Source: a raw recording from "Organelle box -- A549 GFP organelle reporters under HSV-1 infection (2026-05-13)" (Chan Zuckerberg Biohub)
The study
Live A549 human lung adenocarcinoma cells, each well carrying one GFP-tagged organelle marker, were left uninfected or infected with mCherry-tagged herpes simplex virus 1 (HSV-1) at MOI 3 and imaged on a spinning-disk confocal. The collection pairs organelle reporters with label-free phase, virus and DNA channels.

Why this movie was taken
It is one of 9 uninfected control fields (well A4) for the VPS35 marker, to set beside 15 infected fields (well B4). Four panels show one field. Top left: GFP-VPS35 (retromer / endosomes), the archive's maximum projection, which may not span the full cell depth. Top right: label-free phase reconstructed from brightfield, one plane. Bottom left: the virus's mCherry channel, one plane; no virus was added to this well. Bottom right: Hoechst (DNA), one plane. There are 8 frames, 3 h apart, at 0 to 21 h after virus was added to the infected wells; 0.352 µm per pixel. Cells can move, divide or detach unseen between frames. Fluorescence has fixed contrast and gamma 0.7, and the brightest parts can saturate. There is no correction for bleaching, drift or focus. Fields of one well may overlap and are not independent replicates.

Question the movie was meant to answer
Without virus, do the VPS35 signal, cell shape, cell number and nuclei change over 21 h, and if so how?

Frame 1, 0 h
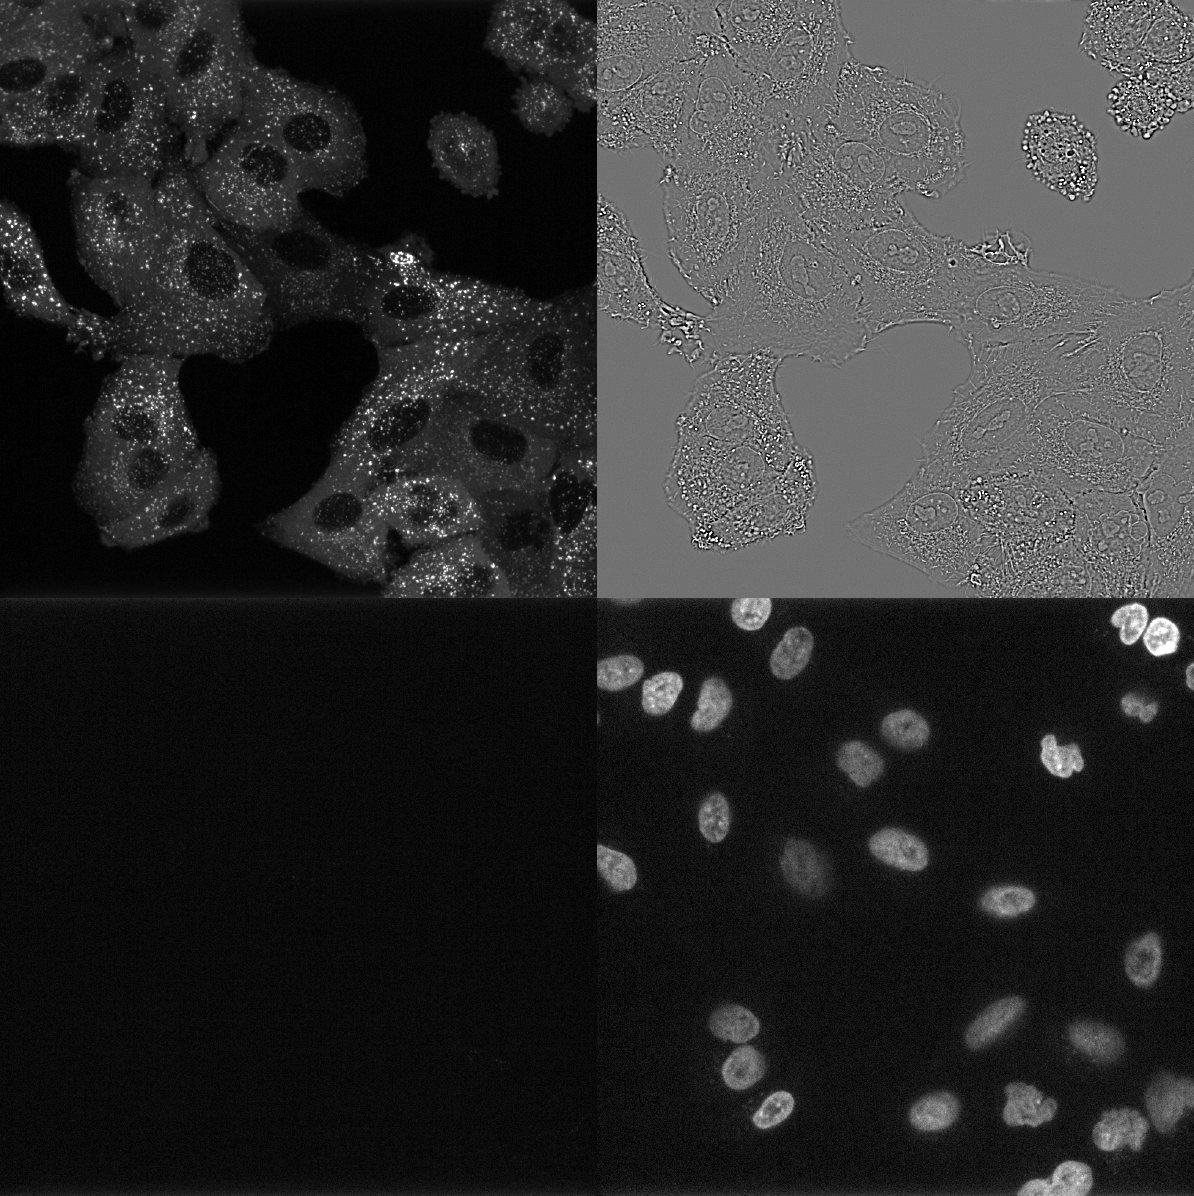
These A549 cells, an epithelial line from a lung adenocarcinoma, carry GFP on VPS35, the core subunit of retromer. Retromer is known to cycle between cytosol and endosomes, where it helps sort cargo such as receptors into tubules bound for the Golgi or plasma membrane, sparing it from lysosomal degradation (PMC5577995). Puncta therefore report mainly endosome-bound VPS35, and the haze between them probably includes the cytosolic pool. This uninfected well tests how far endosomes, cell shape, number and nuclei drift through growth, crowding and imaging alone, the baseline for judging HSV-1 effects.

At the start, the cells form spread, joined islands covering nearly two thirds of the field, with open space left to occupy. VPS35 sits in many scattered puncta over a dimmer cytoplasm and is largely excluded from nuclei; brightness differs between neighbours, probably through unequal reporter expression. One exception is a tight knot of bright VPS35 rings in the bright central cell, at the base of a ruffle facing open space. These may be enlarged endosomes taken in from the ruffle, since the retromer partner SNX5 coats new macropinosomes in other cells (PMC2576169). Most of the roughly thirty nuclei are smooth ovals in interphase, with nucleoli evident in phase, and I see no clear mitotic figure. Two compact, granular cells, one of them isolated, and several flat cells in the lower-right island have lobed or indented nuclei. They may be stressed or simply variants of this aneuploid line, but virus is not the cause: none was added, and the mCherry channel is essentially empty.

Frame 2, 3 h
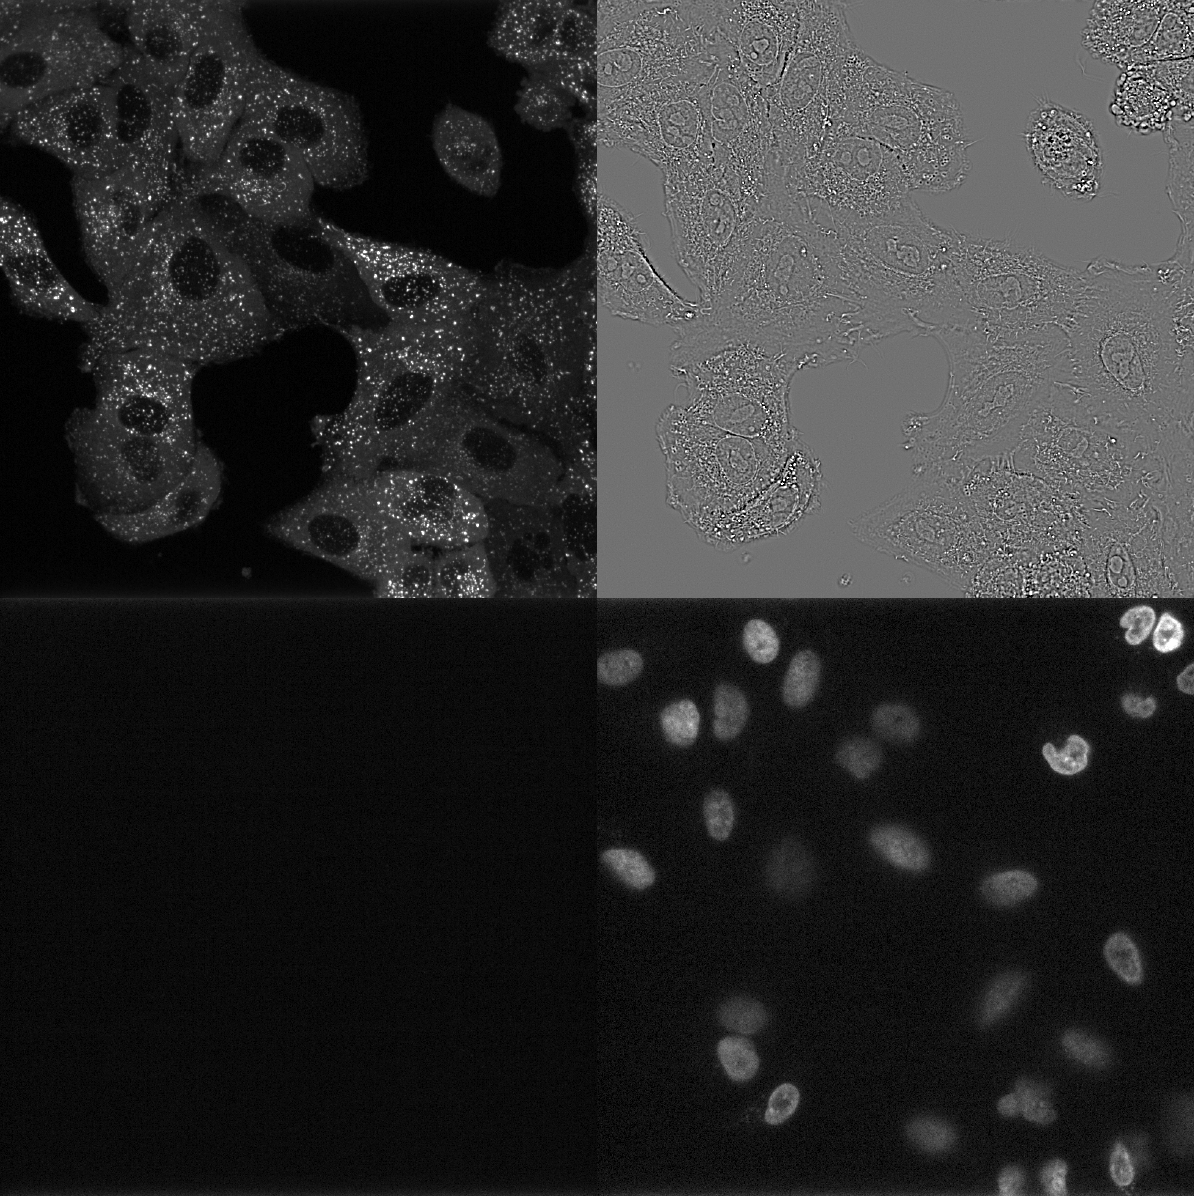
The uninfected cells keep remodelling their edges while the endosomal retromer pattern holds. VPS35 stays in scattered puncta, with unequal brightness between neighbours and dim nuclei, so I see no wholesale loss from endosomes. The knot of bright VPS35 rings in the central cell has gone along with its ruffle, as a transient uptake site would, and that cell's puncta now crowd between its nucleus and the free edge. Individual puncta cannot be followed across 3 h.

The isolated granular cell has smoothed its knobbly margin into a lens shape without growing, its area staying near 550 µm². Its surface blebs have probably quietened, which argues against progressive death, but it has not yet spread further. Its nucleus remains deeply indented, now C-shaped. The cell at the left border has replaced a ragged protrusion with a smooth, tapered tip, and a cell in the lower-right island pushes a short lobe into the gap, both consistent with actin-driven protrusion and retraction.

Nuclear number is roughly stable, with no clear mitosis. Many flat cells' nuclei are dimmer and blurred while those of compact cells stay sharp, so a focal shift explains this better than DNA loss. The mCherry channel remains empty.

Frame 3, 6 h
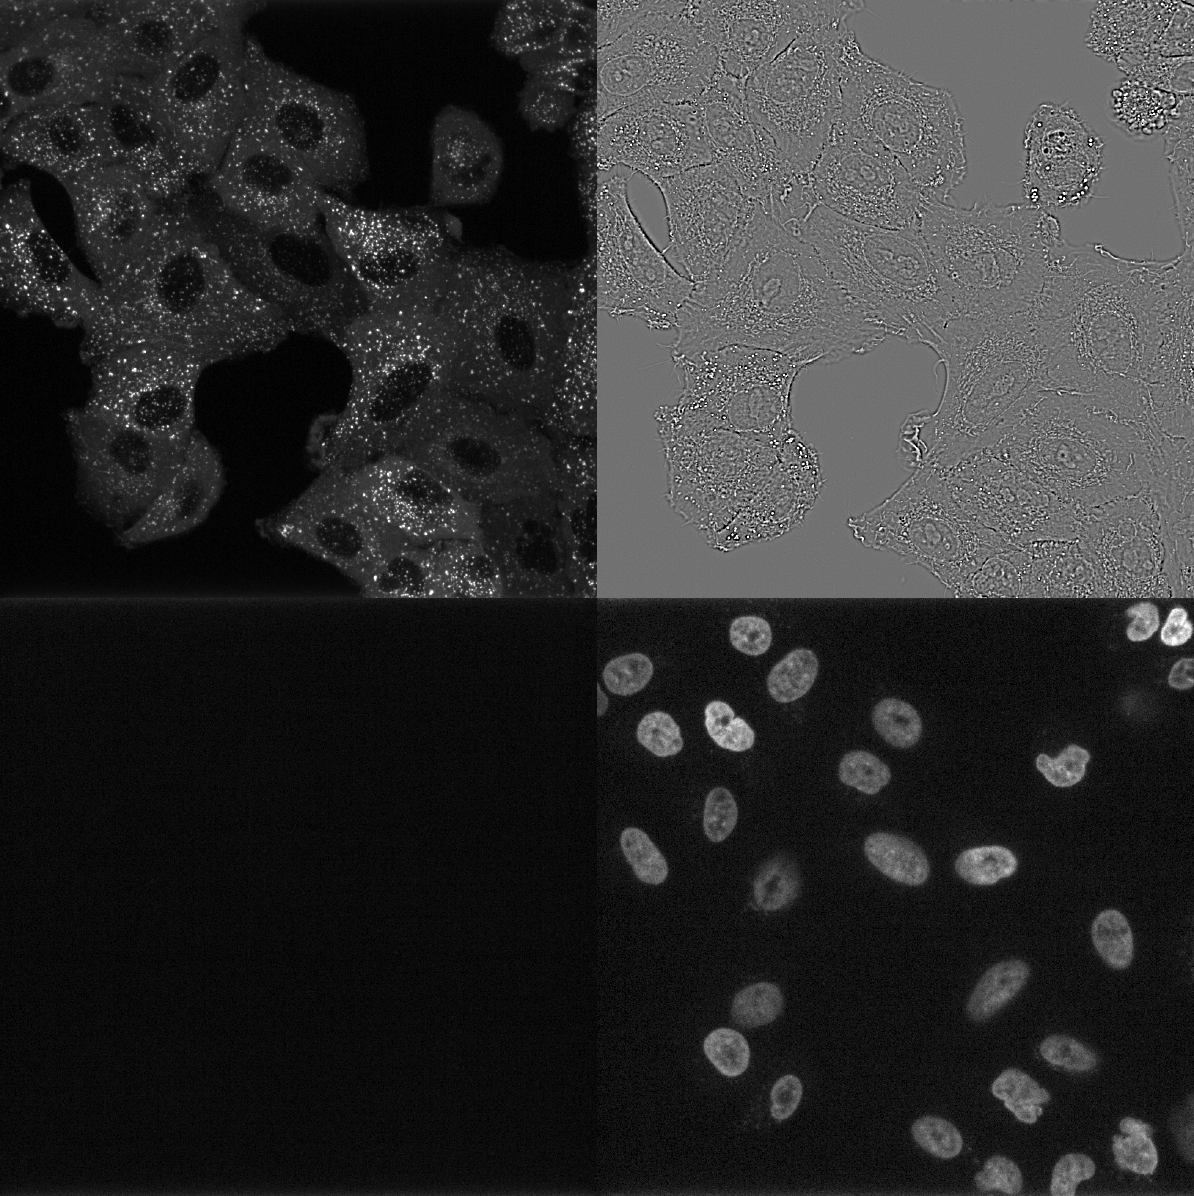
The uninfected cells keep migrating and spreading, and neighbouring edges are meeting. The left-border cell now touches the island above it, closing what was an open cleft into a lens-shaped gap, probably through lamellipodial advance. At the central clearing, a cell margin has thrown up a curled fold, most likely an actin ruffle. The isolated cell is broader and more angular, its area up by about a fifth to roughly 650 µm², so it is now spreading rather than dying, although it stays granular with an indented nucleus.

Retromer remains punctate across the field. In the bright central cell, the nucleus has shifted but VPS35 puncta stay packed on its free-edge side, as they were at 3 h; such lopsided clustering can therefore occur and persist without virus.

Most nuclei are sharp again, supporting the earlier focal explanation over DNA loss. One upper-left nucleus now shows a deep notch, which could be new folding or a view revealed by better focus. Nuclear number is roughly unchanged, no mitosis is evident, and mCherry stays empty.

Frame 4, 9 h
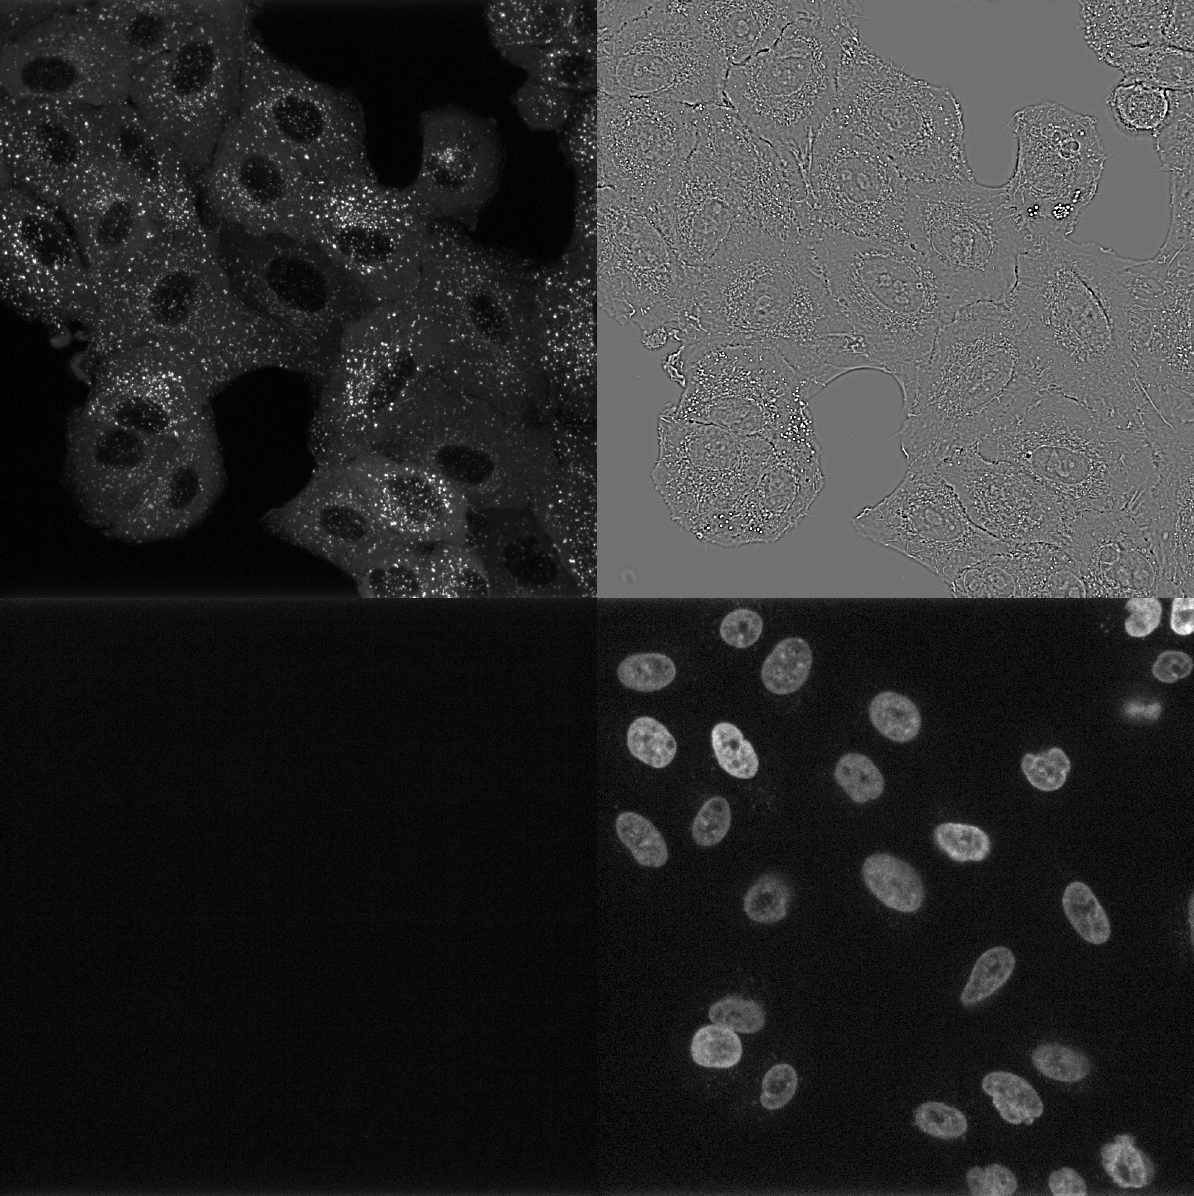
The islands are knitting together. The lens-shaped gap at the left border has closed, and the formerly isolated cell has broadened and joined the central island, which continued spreading explains better than death. Its VPS35 puncta now gather beside the nuclear indentation, where the centrosome and recycling endosomes often sit, so the notch may be pressed in by that organelle cluster. In the lower-left island, two nuclei that had drifted apart abut again, and the upper cell's puncta still crowd to one side of its nucleus, as they have since the start, another virus-free case of perinuclear clustering. The fold at the central clearing has resolved into a smooth margin, as a transient ruffle would.

The small round cell near the upper right has turned from granular to smooth-edged, and its faint DNA is now a compact bar. This is probably a metaphase plate, blurred because a rounded cell sits high, though condensed dying chromatin is possible. The upper-left nucleus has largely lost its notch, so that shape was reversible or a matter of orientation. mCherry remains empty.

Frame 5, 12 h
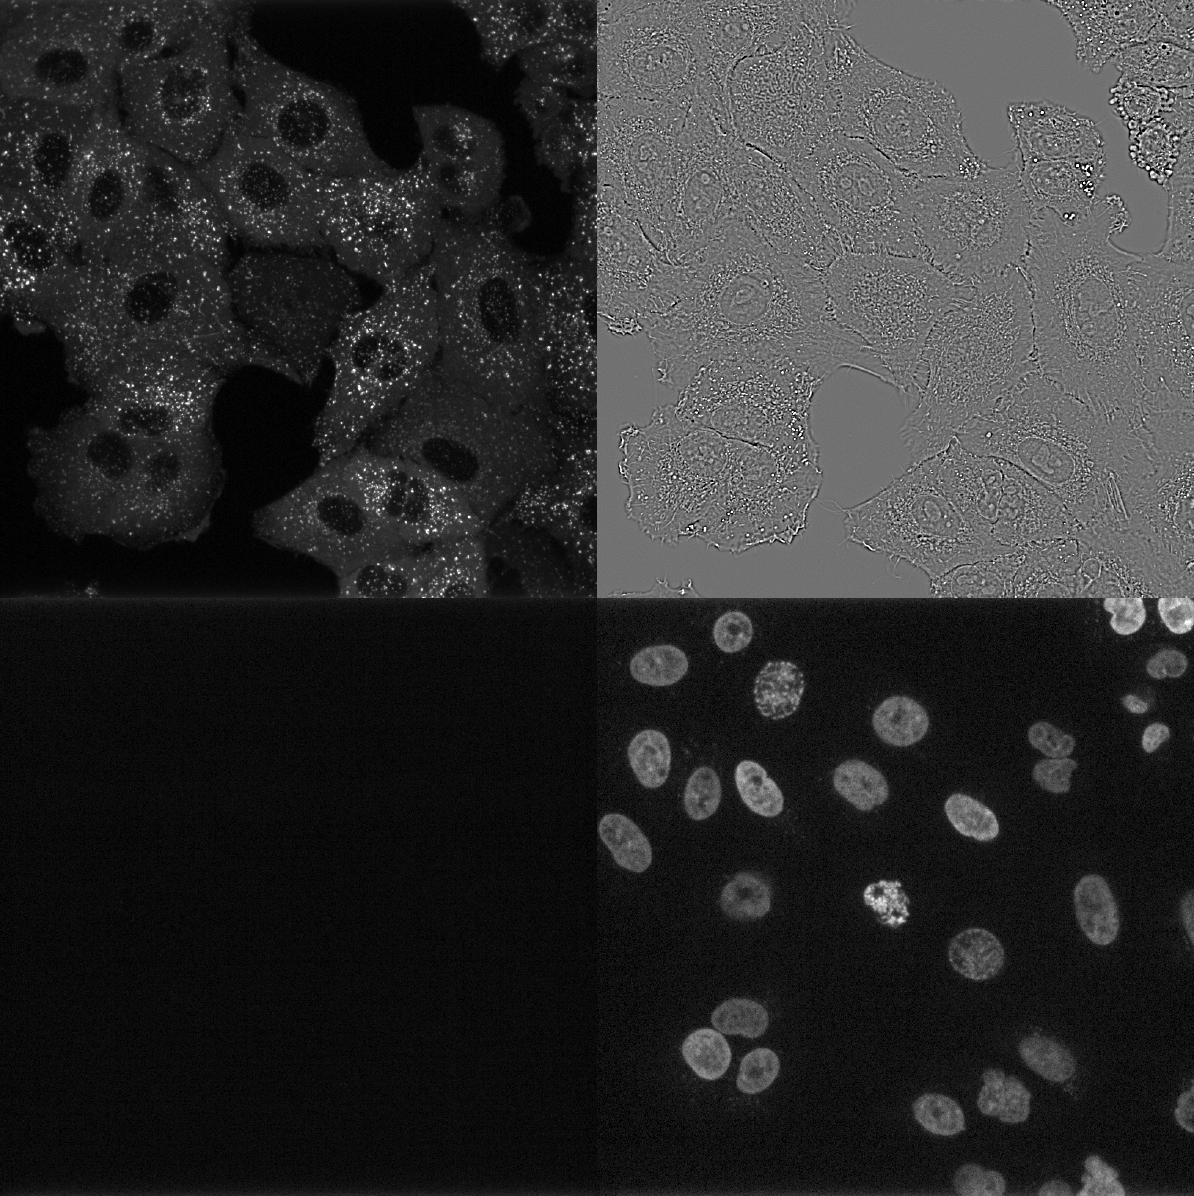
The uninfected cells here have entered a wave of division. Near the upper right, the 9 h bar has become two small nuclei in paired, blebbing cells, strongly favouring metaphase over dying chromatin. The formerly isolated cell's single indented nucleus has been replaced by two smaller ones with a phase boundary between them, so it too probably divided unseen, although separation of a lobed nucleus is possible.

In the dim central cell, chromatin has condensed into bright clumps, nucleoli have vanished and VPS35 haze fills the former nuclear void. Its envelope has probably broken down, as in prometaphase, though the cell has barely rounded. An upper-left nucleus shows threadlike chromatin but still excludes VPS35, fitting prophase with an intact envelope. A third, rounder and finely granular, may be in early prophase.

In the lower right, a nucleus that was lobed from the start is now split by a seam visible in phase into two abutting nuclei with their own nucleoli, and VPS35 outlines two separate voids. It may have divided unseen, or its lobes may have parted. The lower-left island keeps spreading outward, VPS35 remains punctate elsewhere, and mCherry is empty.

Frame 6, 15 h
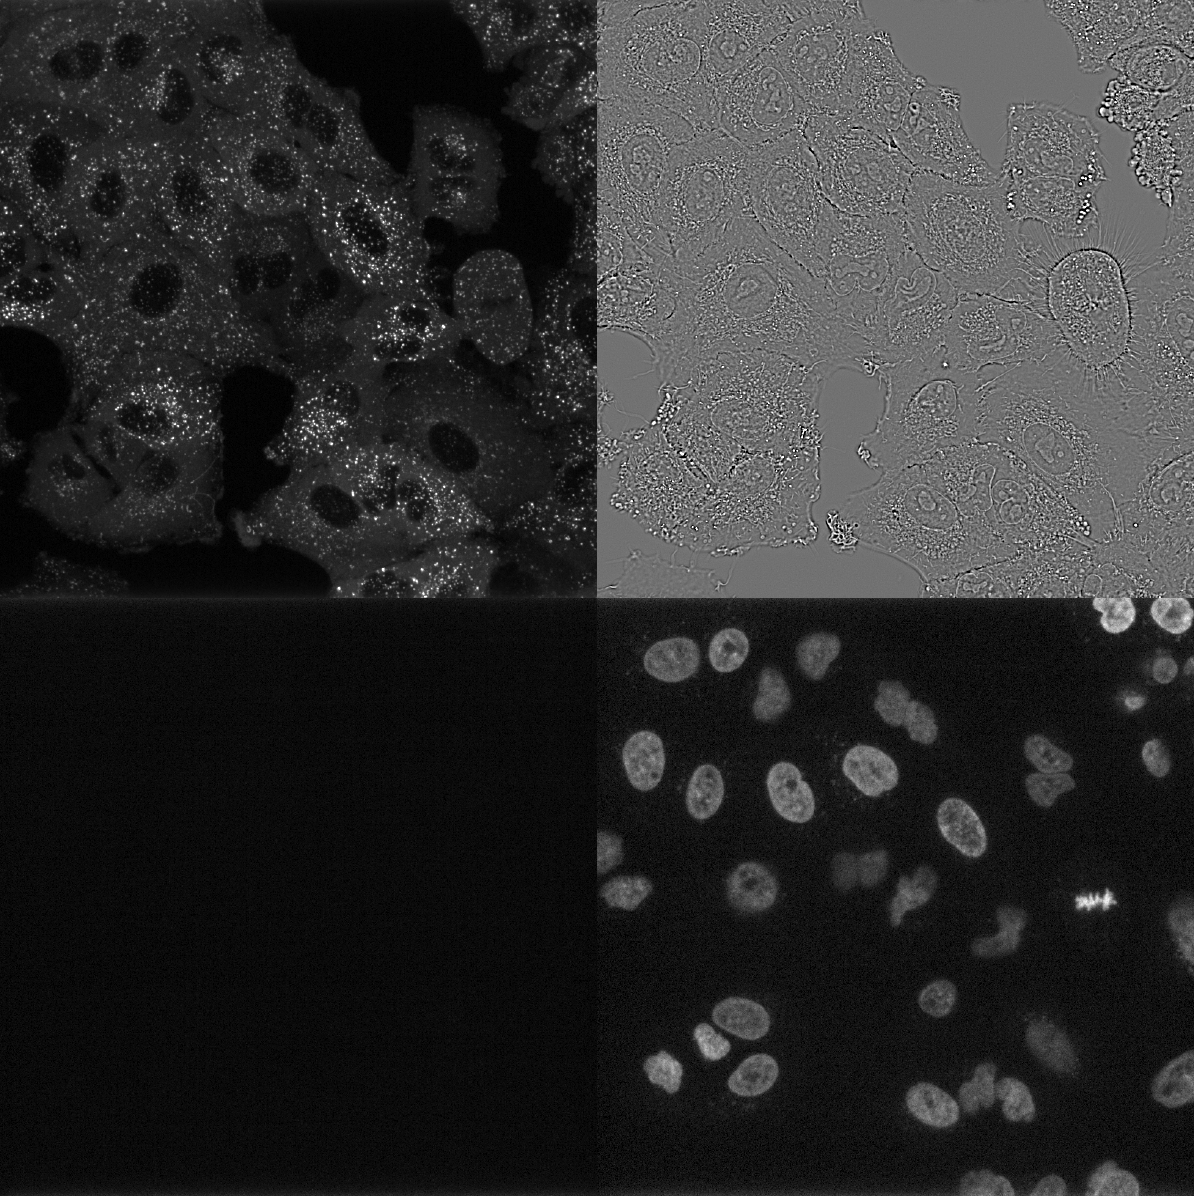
The division wave is delivering daughters and crowding the uninfected islands. The central prometaphase cell has become two dim cells, the upper-left prophase nucleus two smaller nuclei, and the finely granular one now looks to have been early prophase: a bright, puncta-rich pair stands in its place, one cell extending into the clearing. Paired smaller nuclei in the left-border cell's place, in the lower-left island, with a cleft between cells, and near the upper edge suggest further unseen divisions.

Right of centre, a flat interphase cell has rounded into metaphase, its chromosomes aligned in a plate with arms protruding. Fine retraction fibres still tether it to its former footprint. VPS35 haze fills the former nuclear space, as expected after envelope breakdown, though puncta persist.

Several daughter nuclei are dim, lobed or bent, probably because they are still re-expanding, so irregular nuclei alone do not indicate infection. The two abutting lower-right nuclei have parted slightly but stay in contact, and their combined area has not fallen. mCherry remains empty.

